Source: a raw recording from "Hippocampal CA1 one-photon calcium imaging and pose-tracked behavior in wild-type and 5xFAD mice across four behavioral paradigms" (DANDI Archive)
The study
The collection (201 sessions, 47 mice) was made for asking how CA1 cells represent place, movement, objects and context across days, genotypes and treatments, in open fields and a contextual fear task.

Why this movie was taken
It is one of many recordings, not chosen for what it shows. A wild-type female, 7 months old, moves freely in a 44 x 44 cm arena with four fixed objects, day 2 of 4. Dorsal CA1 is imaged through a GRIN lens with a head-mounted miniscope; GCaMP6s (AAV, CAG promoter) brightens as calcium rises in active neurons. Left: fluorescence, fixed contrast. Right: local rise above each pixel's 30th percentile in the clip, diffuse background removed, black 0 to white +10% dF/F; field-wide changes show only on the left. The clip starts 350 s into the session: 59.43 s, 178 frames, about 0.34 s apart, each averaging 10 raw frames, so faster changes are blurred. Pixel 2.22 µm. Motion-corrected by the authors; lossy compression; no bleaching correction stated. The animal is not shown. Scored behaviour: mean speed 0-9 cm/s; object 4 at 29.3-30.0 s; object 2 at 43.0-45.3 and 45.6-46.3 s; rearing 1.0-2.6 and 33.7-34.5 s; centre 0.0-0.5, 17.1-18.0 and 40.6-49.8 s; corner from 53.8 s.

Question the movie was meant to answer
Which spots in the field change in brightness, when, and does this relate to the mouse's position, speed or object visits?

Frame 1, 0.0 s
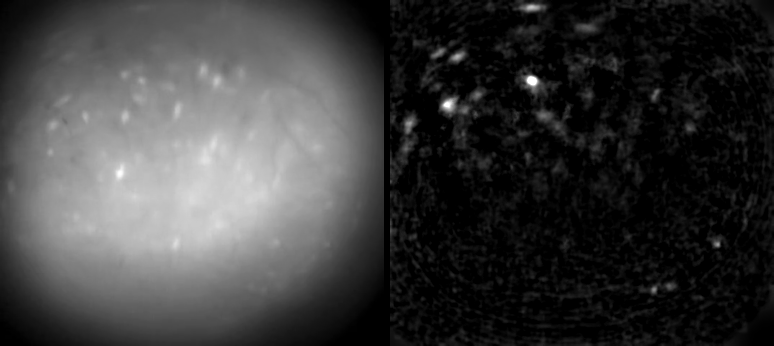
Dorsal CA1 is seen here through a GRIN lens. It is a sheet of tightly packed pyramidal cells, with scattered interneurons, driven mainly by CA3 and entorhinal inputs. In other work, many CA1 pyramidal cells fire bursts only when the animal crosses a particular place, so a small, changing subset is active at any moment. Spikes open voltage-gated calcium channels, and GCaMP6s reports the calcium with a rise of tenths of a second and a decay of a second or more, so a glowing cell may have fired shortly before. The CAG promoter is not cell-type specific, so pyramidal identity is probable rather than shown. The clip tests whether these events follow place, speed or object visits.

At the start, with the mouse scored in the arena centre, activity is sparse. One compact soma exceeds the +10% ceiling, a second nearby is almost as strong, and a handful of weaker cells glow around them and toward the lens margin, where lens aberration may stretch their outlines. The brightest soma in the raw view shows no local rise, so its brightness probably reflects high indicator expression or resting calcium rather than current firing. The broad haze is mostly out-of-focus tissue and neuropil fluorescence. One frame cannot tell whether the active cells are rising or decaying.

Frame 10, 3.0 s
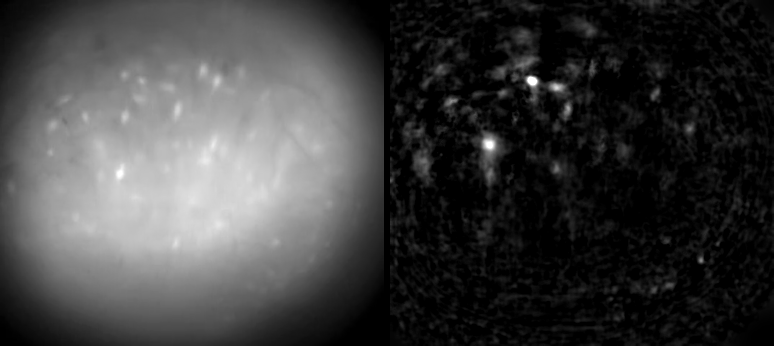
The active set in CA1 is turning over within seconds, as expected if different cells are driven one after another. The second-strongest soma from the start fades progressively to a faint glow, consistent with firing that has stopped and calcium being pumped out. The brightest soma stays above the display ceiling throughout. In the raw view, where it is not clipped, its contrast with its surroundings holds steady, so it is probably still firing rather than decaying unseen from one large transient. A neighbour beside it switches on by about 0.7 s and stays lit, just before the scored rearing bout.

A new cell appears by 2.0 s, late in that bout, and is still brightening at 3.0 s, after rearing has ended. This climb is probably continued firing, with GCaMP6s accumulating the signal. The streak trailing from its soma came up with it, and may be an obliquely viewed dendrite or active neuropil. One coincidence cannot separate rearing from location, and most cells did not join in.

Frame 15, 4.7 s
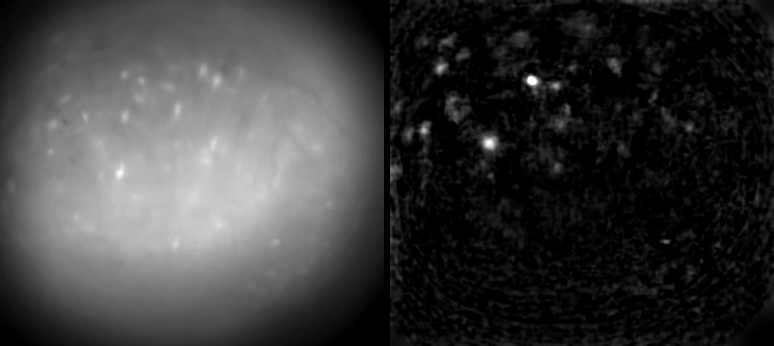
The recruited cell has probably slowed or stopped firing. It peaks around 3.0-3.4 s and its soma is slightly dimmer by 4.7 s, while the streak beside it fades almost completely. If the streak is a dendrite, its high surface-to-volume ratio would let pumps clear calcium faster than in the soma. Active neuropil falling silent would look the same.

The active set keeps changing. The neighbour beside the brightest soma fades steadily, so its drive has probably ended. A compact cell toward the near side margin switches on between 3.4 and 3.7 s, peaks at about 4.0 s and is only about a quarter dimmer by 4.7 s, too little decay to tell a brief burst from firing that continues. A second cell climbs more gradually from 3.4 to 4.4 s and holds, alongside a diffuse patch that is probably out-of-focus cells or neuropil. Their overlapping onsets could reflect common input, though a slight focus shift is possible. No rearing or object visit is scored here, so neither is needed for these onsets. The brightest soma remains above the ceiling with steady raw contrast.

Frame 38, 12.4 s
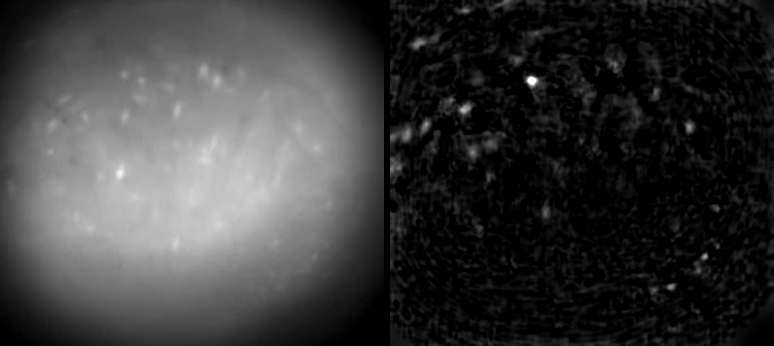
The cell recruited during rearing is winding down over several seconds. It dims gradually through 7.4 s, is about half as bright by 8.7 s and faint at 12.4 s. That tail probably reflects tapering firing plus slow GCaMP6s decay after a large calcium load. A soma beside it appears by 8.7 s and stays faintly active, so adjacent cells are not locked in time.

Another cell switches on by 6.0 s, fades by 9.7 s and recovers by 12.4 s, as if it received two separate bouts of drive. A cell on the opposite side of the field strengthens slowly and stays lit. Small spots also accumulate near the far lens margin by 11.1 s; these could be active cells or a slight focus shift.

The brightest soma has exceeded the ceiling for over 12 s, and its unclipped raw contrast stays near 16% above its surroundings, which rules out a single decaying transient. Repeated firing is likely, though persistently raised calcium remains possible. From 0.8 s the mouse stays by the wall and averages only 0-3 cm/s, so one place or near-immobility could hold this cell on. The turnover of the others needs little travel.

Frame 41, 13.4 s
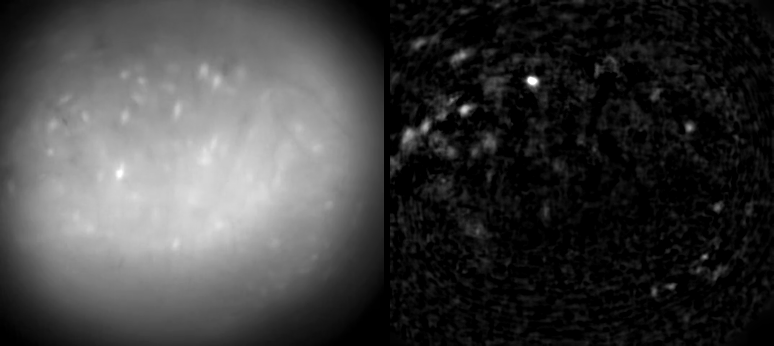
CA1 swaps a few members of its active set as the mouse starts to run, from about 1 cm/s to 9 cm/s at 12-14 s, while its strongest cells carry on. An elongated cell near the lens margin is faintly visible by 12.8 s and clearer at 13.1-13.4 s, while its neighbour closer to the edge dims. Drive is probably passing from one cell to another, although their proximity does not show that they are connected. Two adjacent cells at the side margin strengthen by 12.8-13.1 s and then level off, consistent with a short bout of firing or shared input. The cell on the opposite side stays steadily lit, so the change is selective.

The raw haze brightens by about 8% over the same second. Because it accompanies the burst of movement, neuropil activity is a plausible source, but a focus change could do the same. The small far-margin spots mostly become weaker and less distinct, so a slight focus shift remains plausible for them.

The brightest soma stays above the ceiling. No rearing, object or centre visit is scored, so these changes again occur without them.

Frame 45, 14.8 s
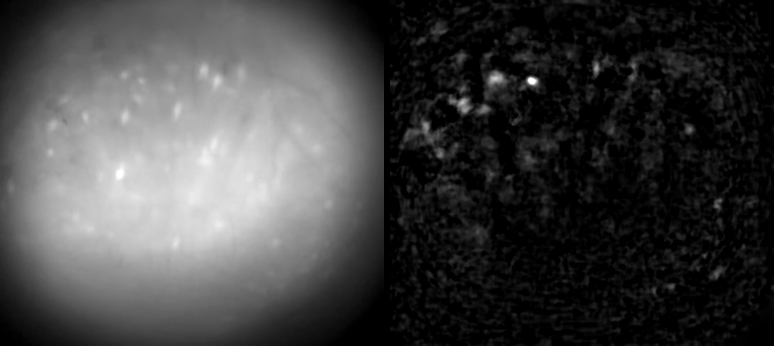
A CA1 cell near the brightest soma is newly driven. It is only a faint patch at 13.4 s, climbs quickly to a peak around 14.1-14.4 s and begins to dim by 14.8 s. That rise of about a second fits a short burst of spikes reported by GCaMP6s. The broad glow around and below its core rises with it, so part of the signal probably comes from its dendrites, neuropil or a slightly out-of-focus neighbour. A small spot farther along strengthens more slowly and is clearest at 14.8 s.

Meanwhile the pair at the side margin, the elongated marginal cell and the cell on the opposite side fade, as expected once firing slows. The far-margin spots also weaken over the same second. Such widely separated fading could be several cells falling quiet, but a small focus shift could contribute; it would not easily explain the strong local onset.

The brightest soma is still above the ceiling, but its unclipped raw contrast has begun to fall, by about a quarter. After 12 steady seconds beside the wall at near standstill, this decline starts as the mouse runs, so its firing has probably slowed. No rearing, object or centre visit is scored here.

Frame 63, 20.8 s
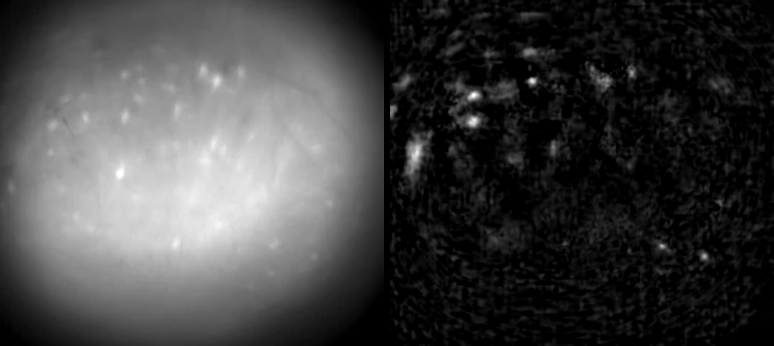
CA1 activity passes through several short-lived groups of cells. One soma toward the side margin is lit by 16.8 s, before the scored centre visit (17.1-18.0 s). Its neighbour follows by 17.8 s and is strongest around 18.5 s as the first fades; both are faint by 19.8 s. Entering the centre therefore cannot have triggered the first cell, though an approach-related place signal remains possible. The cells lit during the earlier centre moment are mostly different, but the centre covers many positions.

Around 19.8-20.1 s, just after the mouse enters a corner (19.2 s), two compact somata and an elongated patch at the side margin switch on together. By 20.8 s two small far-margin spots have also sharpened. Shared drive or a shared place could recruit them, but a focus shift may contribute, especially at the margins. The elongated patch could be an aberrated soma or neuropil.

The persistently brightest soma has clearly weakened. Its raw contrast has been falling since about 13 s and has halved by 17-19 s, slower than GCaMP6s decay alone would predict, so its firing probably tapered. The cell beside it also fades, after staying lit through about 16.8 s.

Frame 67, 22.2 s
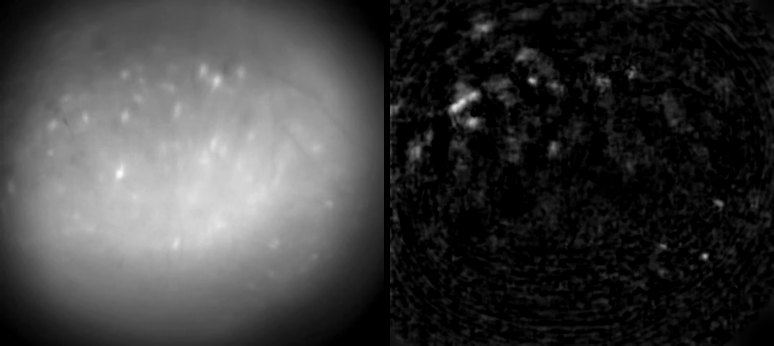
A local group of CA1 cells is recruited in sequence. Beside the two somata that had just switched on, a third source is only a faint smear at 20.8 s, is distinct by 21.2 s and strengthens to a peak at 21.8 s. By then a bright bridge joins it to the upper soma, while both original somata have dimmed. The newcomer is probably a neighbour driven about a second after them. It appears as the mouse leaves the corner for the wall (20.9 s), so a changing position could set the order. The bridge could be a process, active neuropil or a slightly defocused cell, so it does not show that the cells are connected.

The elongated patch at the side margin fades steadily. It rose with the two somata but loses its signal sooner, so shared onset did not mean shared duration. At the far margin, one spot fades as another sharpens. These opposite changes argue against a uniform focus shift, though a tilt could still contribute.

No rearing, object or centre visit is scored, so this sequence needs none of them.

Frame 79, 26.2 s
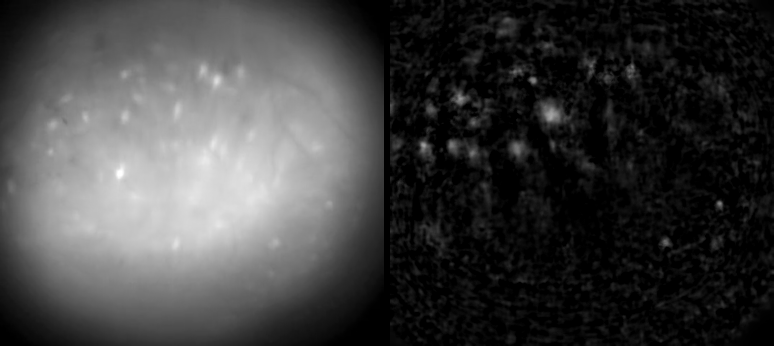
CA1 hands activity from the earlier cluster to a new set of sources after the mouse enters a corner (23.6 s). The bridge and the soma below it hold through about 23.8 s, then fade to remnants by 24.8 s. Their drive has probably ended, with GCaMP6s decay setting the tail.

As the cluster fades, two sources rise together at 24.2 s. One lies at, or within a cell's width of, the place of the soma lit at 16.8 s, so it is probably the same cell or its immediate neighbour driven again. It peaks around 24.5 s and is down to about half by 26.2 s. The other grows out of a weak patch already present at 22.8 s and stays lit longer. A fainter neighbour joins by 25.5-26.2 s, and a third, larger source appears around 25.5 s and is strongest at 25.8-26.2 s. This later onset argues against one focus shift. The recurring source is as compact as an ordinary soma, whereas the other two are half again as wide, so each of these may be a defocused cell or several cells with their neuropil.

The earlier lighting came by the wall and this one in a corner, so neither zone alone defines that cell's drive. No rearing, object or centre visit is scored.

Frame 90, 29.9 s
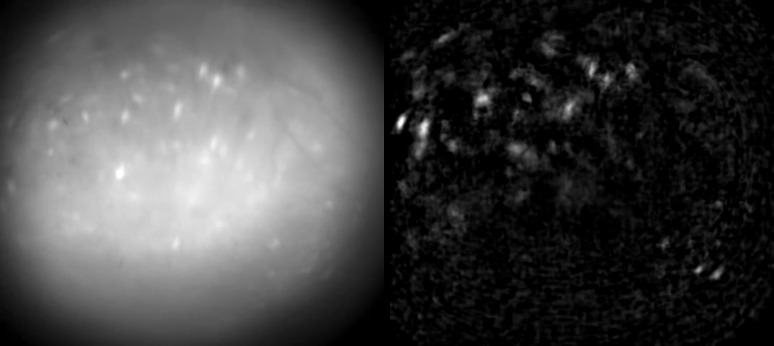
CA1 passes activity to a set of cells at and near the side margin, mostly before the scored object 4 visit (29.3-30.0 s). The largest broad source fades over about three seconds, consistent with slowed firing and calcium clearance, while its broad neighbour only dips and partly recovers by 29.5 s. One marginal soma is bright by 27.5 s and still strong at 29.9 s. Its inward neighbour is weak until 28.2 s, then climbs steeply to peak near 29.2 s, so they are probably driven in turn. The soma that fired at 24.2 s in the corner fires again, peaking around 28.2 s by the wall, and is already waning when the visit begins. Its repetition within four seconds in another zone means that a single corner field does not describe it.

Arrival at the object cannot have started these responses, though approach, position or speed could have. Another source grows from 28.5 to 29.9 s beside a dark hollow; nearby steadily labelled cells do not shift, so sideways movement is an unlikely cause. Elongated upper-margin patches also brighten together by 28.2 s, so a focus shift is possible. At the far margin, one spot appears by 27.5 s while older ones weaken, which a uniform focus shift explains poorly.

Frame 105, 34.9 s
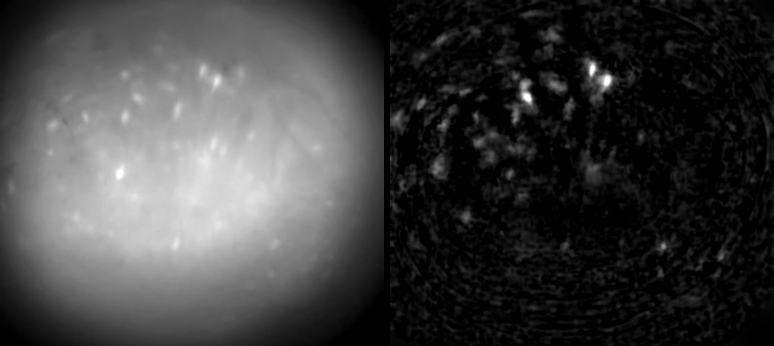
CA1 moves from the margin cells active around the object 4 visit to cells farther inward, with different time courses. The two margin somata fade over about two seconds after the visit, consistent with slowed firing and calcium clearance. The source beside the dark hollow dims by 30.9 s, then an elongated soma at the same spot flares at 31.6 s and is down to about a third by 34.2 s, which fits a second short burst. Its inward neighbour instead ramps from a faint spot at 29.9 s to a strong signal at 33.2 s, probably through continued firing.

That ramp precedes the scored rearing (33.7-34.5 s), so rearing cannot have started it. In an adjacent pair near the lens margin, one soma peaks around 31.6 s, dips and recovers by 34.2 s, though its raw contrast hardly dips, so the shared haze may shape part of this. The other climbs from about 29 s, steepens after 33 s and stays bright. Rearing did not start that climb, although it could have added to it; so could the corner the mouse had occupied since 32.5 s. An elongated side-margin patch brightens around 32.2 s among arc-like streaks, so a focus change may explain it.

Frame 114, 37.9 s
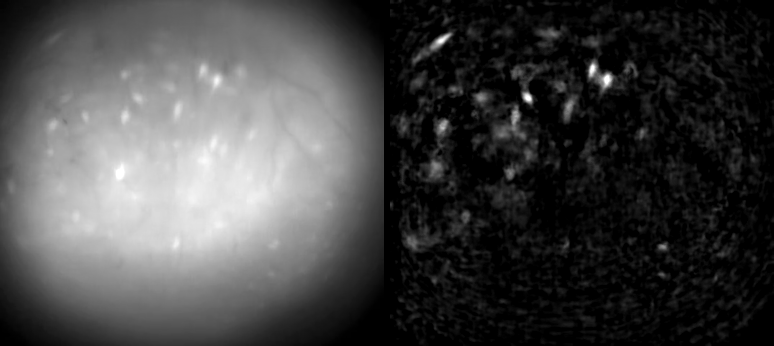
A CA1 source at the lens margin is suddenly driven about half a second after rearing ends, as the mouse is about to leave the corner (35.3 s). It is faint at 34.9 s, saturates the display by 35.2 s, holds to about 36.3 s, then dims and narrows but is still lit at 37.9 s. That fast rise and slow decline fits a burst followed by GCaMP6s decay. It stands out far more from its surroundings than the earlier streaks there, and a matching spot rises in the raw view, so movement alone is a poor explanation. Its elongated outline and tail along the margin could be an aberrated soma, a process or a second cell.

The adjacent pair near the lens margin stays strong for over three seconds after rearing, so its activity is not confined to that bout. Farther inward, one compact soma persists while its immediate companion and an oval patch fade by 36.9 s, so their drive has probably ended.

By 37.9 s the raw haze brightens and vessels look sharper as the mouse moves faster (mean 7 cm/s, up from 4). Neuropil activity or focus may therefore contribute to the new diffuse inward glow. No rearing, object or centre visit is scored here.

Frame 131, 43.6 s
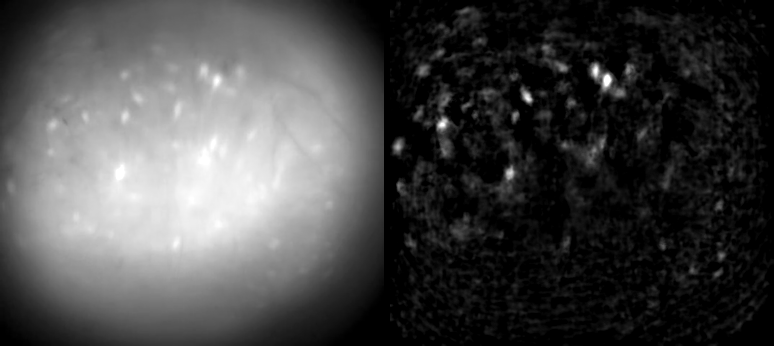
CA1 keeps a stable core active while changing members around it, and two risers precede the behaviour they might be linked to. The soma brightest in the raw view showed no local rise at the start but has been partly lit since about 30 s. It climbs again from 37.9 s, is strong by 41.0 s, then holds. It therefore probably fires too, on top of high expression or resting calcium. Its climb begins before centre entry (40.6 s) and object 2 (43.0 s), so neither started it.

A round source near the side margin appears by 38.9 s and is gone by 41.0 s, which fits a brief bout of drive. Below it, an already faintly active soma strengthens sharply at 42.3-42.6 s and is still bright at 43.6 s. Its rise starts about half a second before the visit; approach, position or speed could drive it.

The adjacent pair stays strong into the centre. Its weaker member reaches the ceiling at about 40.3-41.9 s, during the fastest running, and is already dimming by 43.0 s. The post-rearing margin source decays over several seconds. The late mid-field glow accompanies brighter raw haze, so neuropil, focus or vascular change could explain it.

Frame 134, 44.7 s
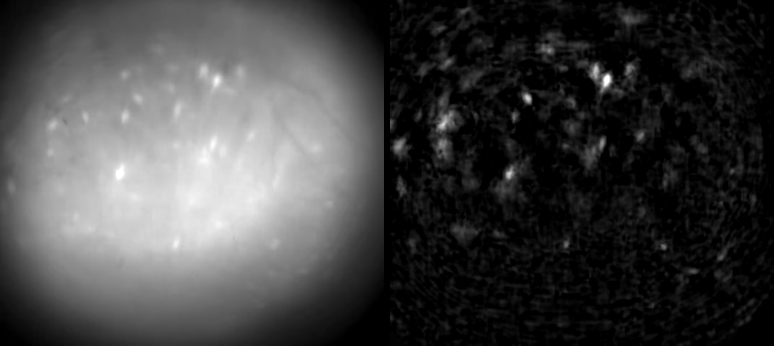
CA1 activity diverges between cells during a single object 2 visit, so being at the object does not drive them as a unit. In the adjacent pair near the lens margin, one soma holds while its partner dims further. That partner had begun to fall around 42.3 s, before contact (43.0 s), so reaching the object did not trigger its decline. The compact inward soma dims a little but persists, and the soma brightest in the raw view dims only slightly.

The side-margin soma that strengthened before the visit loses its bright core after 44.0 s, while a diffuse glow spreads around and below it. Its firing may be slowing as nearby neuropil or defocused cells become active, but a small focus change could blur one soma the same way.

That caution extends to mid-field, where the diffuse glow contracts to an elongated source as the raw haze dims, and to small spots that sharpen while far-margin ones fade. The haze and glow fall together as the mouse slows from about 6 to 3 cm/s, so the earlier glow could be neuropil activity that follows movement as well as an optical change.

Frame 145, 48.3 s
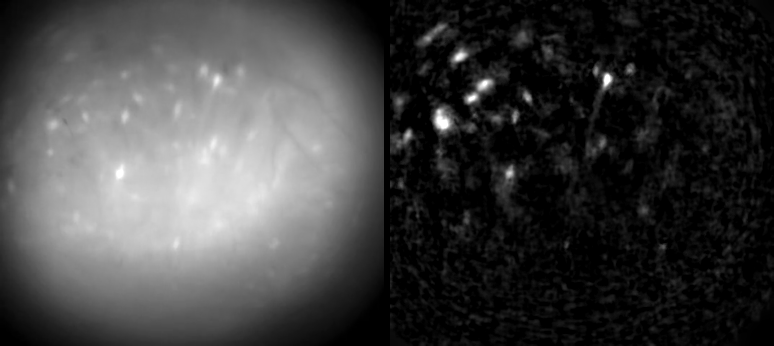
CA1 recruits a local chain of cells that starts around the object 2 contacts and continues after them. Inward of the side-margin soma, one cell is faint at 45.3 s, bright by 46.0 s and sustained to 47.7 s. A second, toward the lens margin, switches on between 47.0 and 47.7 s. A third, beside the first, follows and is strong at 48.3 s. The last two start after contact ends (46.3 s), so touching the object cannot be their only drive; successive positions within the centre or changing speed could be.

The side-margin soma regains a compact core by 46.0 s and grows strongest at 48.3 s, probably from renewed firing. The glow below it fades meanwhile, so that glow is probably a separate source.

The compact inward soma and the dimmer member of the adjacent pair also fade. The other member holds, and a thin streak below it at 48.3 s could be its dendrite, though the raw haze dims then and a focus shift may contribute.

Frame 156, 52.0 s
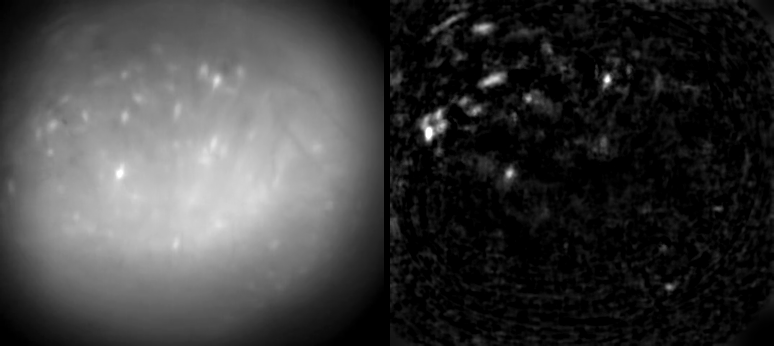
CA1 passes activity along the side-margin group as the mouse leaves the centre (49.8 s). The chain cell that came on last keeps climbing to the ceiling by 48.7 s. The far end of what becomes one elongated source, where a cell had fired at 14 s, lights only at 48.7-49.0 s. This staggered onset suggests a second cell, or activity spreading into a process. The whole source stays saturated until about 50.7 s and is clearly waning by 52.0 s, which fits a strong burst followed by GCaMP6s decay. Its companion dims from 48.7 s, and the chain cell nearer the lens margin fades more slowly.

The side-margin soma breaks into lobes as it dims, while a cell below it is lit at 49.0-49.7 s and then fades. A new soma on its outer side switches on between 50.0 and 50.7 s, once the mouse is back by the wall, and dominates at 52.0 s. A spot rises there in the raw view too, while nearby labelled cells stay in place, favouring fresh firing.

The elongated source rises before the exit and the outer soma just afterwards, so leaving does not trigger both. Changing position would produce this order.

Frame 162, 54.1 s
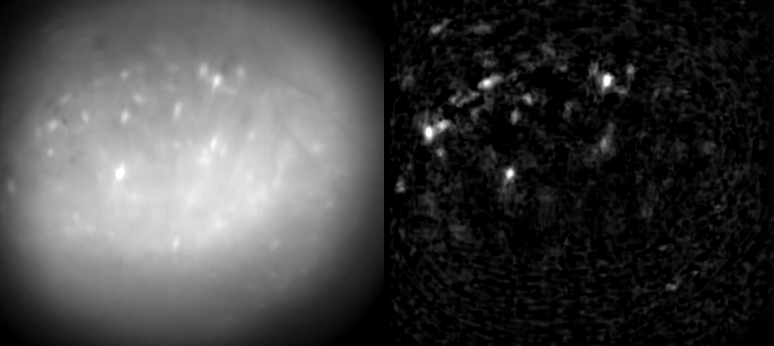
CA1's strongest side-margin cell begins to slow as the mouse leaves the wall for the corner (53.8 s), while the cells recruited around it fall quiet. The outer soma still saturates the local-rise display, but its raw contrast is flat from about 52.0 to 53.4 s and has dropped by roughly a quarter at 54.0 s. Its rise and plateau fall within this one stretch of wall (49.8-53.8 s), as expected of a place-tuned cell, although most earlier stretches of wall left it dark. The lobes beside it dim unevenly, leaving one by 54.1 s. The fainter chain cells weaken too, consistent with slowed firing and calcium clearance. The elongated source shrinks to a brighter core at one end, favouring a soma with a separate process or neighbour over one uniformly active cell.

Farther inward, the soma brightest in the raw view strengthens from about 53.4 s, and a compact soma across the field grows brighter and larger by 54.1 s. Both rises begin around or before corner entry, so arrival alone cannot explain them. The raw haze brightens at the same time, and very bright somata share part of that gain, as may the mid-field glow.

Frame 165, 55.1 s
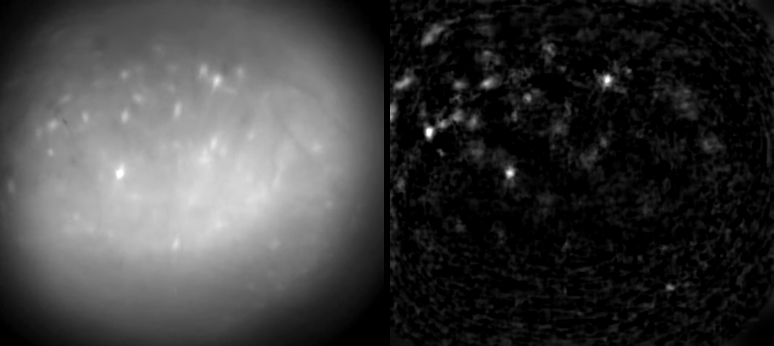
CA1's three strongest cells remain lit as the mouse settles in the corner, while weaker signals around them are replaced almost at once. The outer side-margin soma stays at or near the ceiling and its raw contrast holds at about four-fifths of its peak. Its firing has therefore probably slowed rather than stopped, although GCaMP6s decay after a large calcium load would also sustain it. The soma brightest in the raw view dims only slightly and the compact soma across the field shrinks back a little. Both follow the falling haze, so this need not be a change in firing.

The core of the elongated source and the remaining lobe dim, probably as firing slows. A patch at the side margin was already strengthening at 54.0-54.4 s, so it may be a newly driven cell. Between 54.4 and 54.7 s, however, several diffuse patches appear together, some far across the field, as the raw haze drops and the streaks below the raw-bright soma fade. Vessel contrast does not change across this step, so it gives no sign of refocusing; shared input or an uneven change of haze could produce it. These patches are therefore weak evidence for corner-driven cells, and the fading streaks need not be dendrites falling silent.

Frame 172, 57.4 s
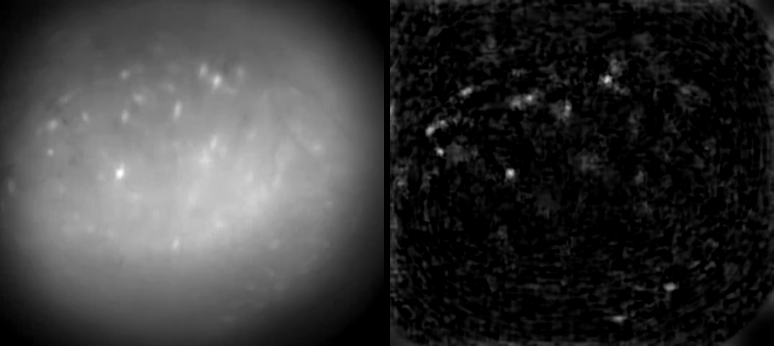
CA1's strongest side-margin cell goes on fading while the mouse stays almost still in the corner (mean 1 cm/s). The outer soma keeps a small saturated core until about 56.7 s, but around it the signal has been falling since corner entry, and its raw contrast is about half its peak by 57.4 s. Ending its activity on leaving the wall, then clearing calcium over a few seconds, would produce this tail. The last step in the local-rise view looks steeper than in the raw view, so the shared dimming of the field probably exaggerates it. A small soma just inward of it strengthens by 56.4 s and then holds, so neighbouring cells again follow different time courses. The soma across the field looks weaker too, but its contrast against its own surroundings does not fall, so it is probably not falling quiet.

Between 55.7 and 56.4 s, the diffuse patches fade as elongated inward sources sharpen and streaks appear along the field edge. That joint change may be a focus shift, although a side-margin patch was already decaying smoothly before it. Two far-margin spots strengthen by 57 s, so they may be real activity, but the shift could contribute.

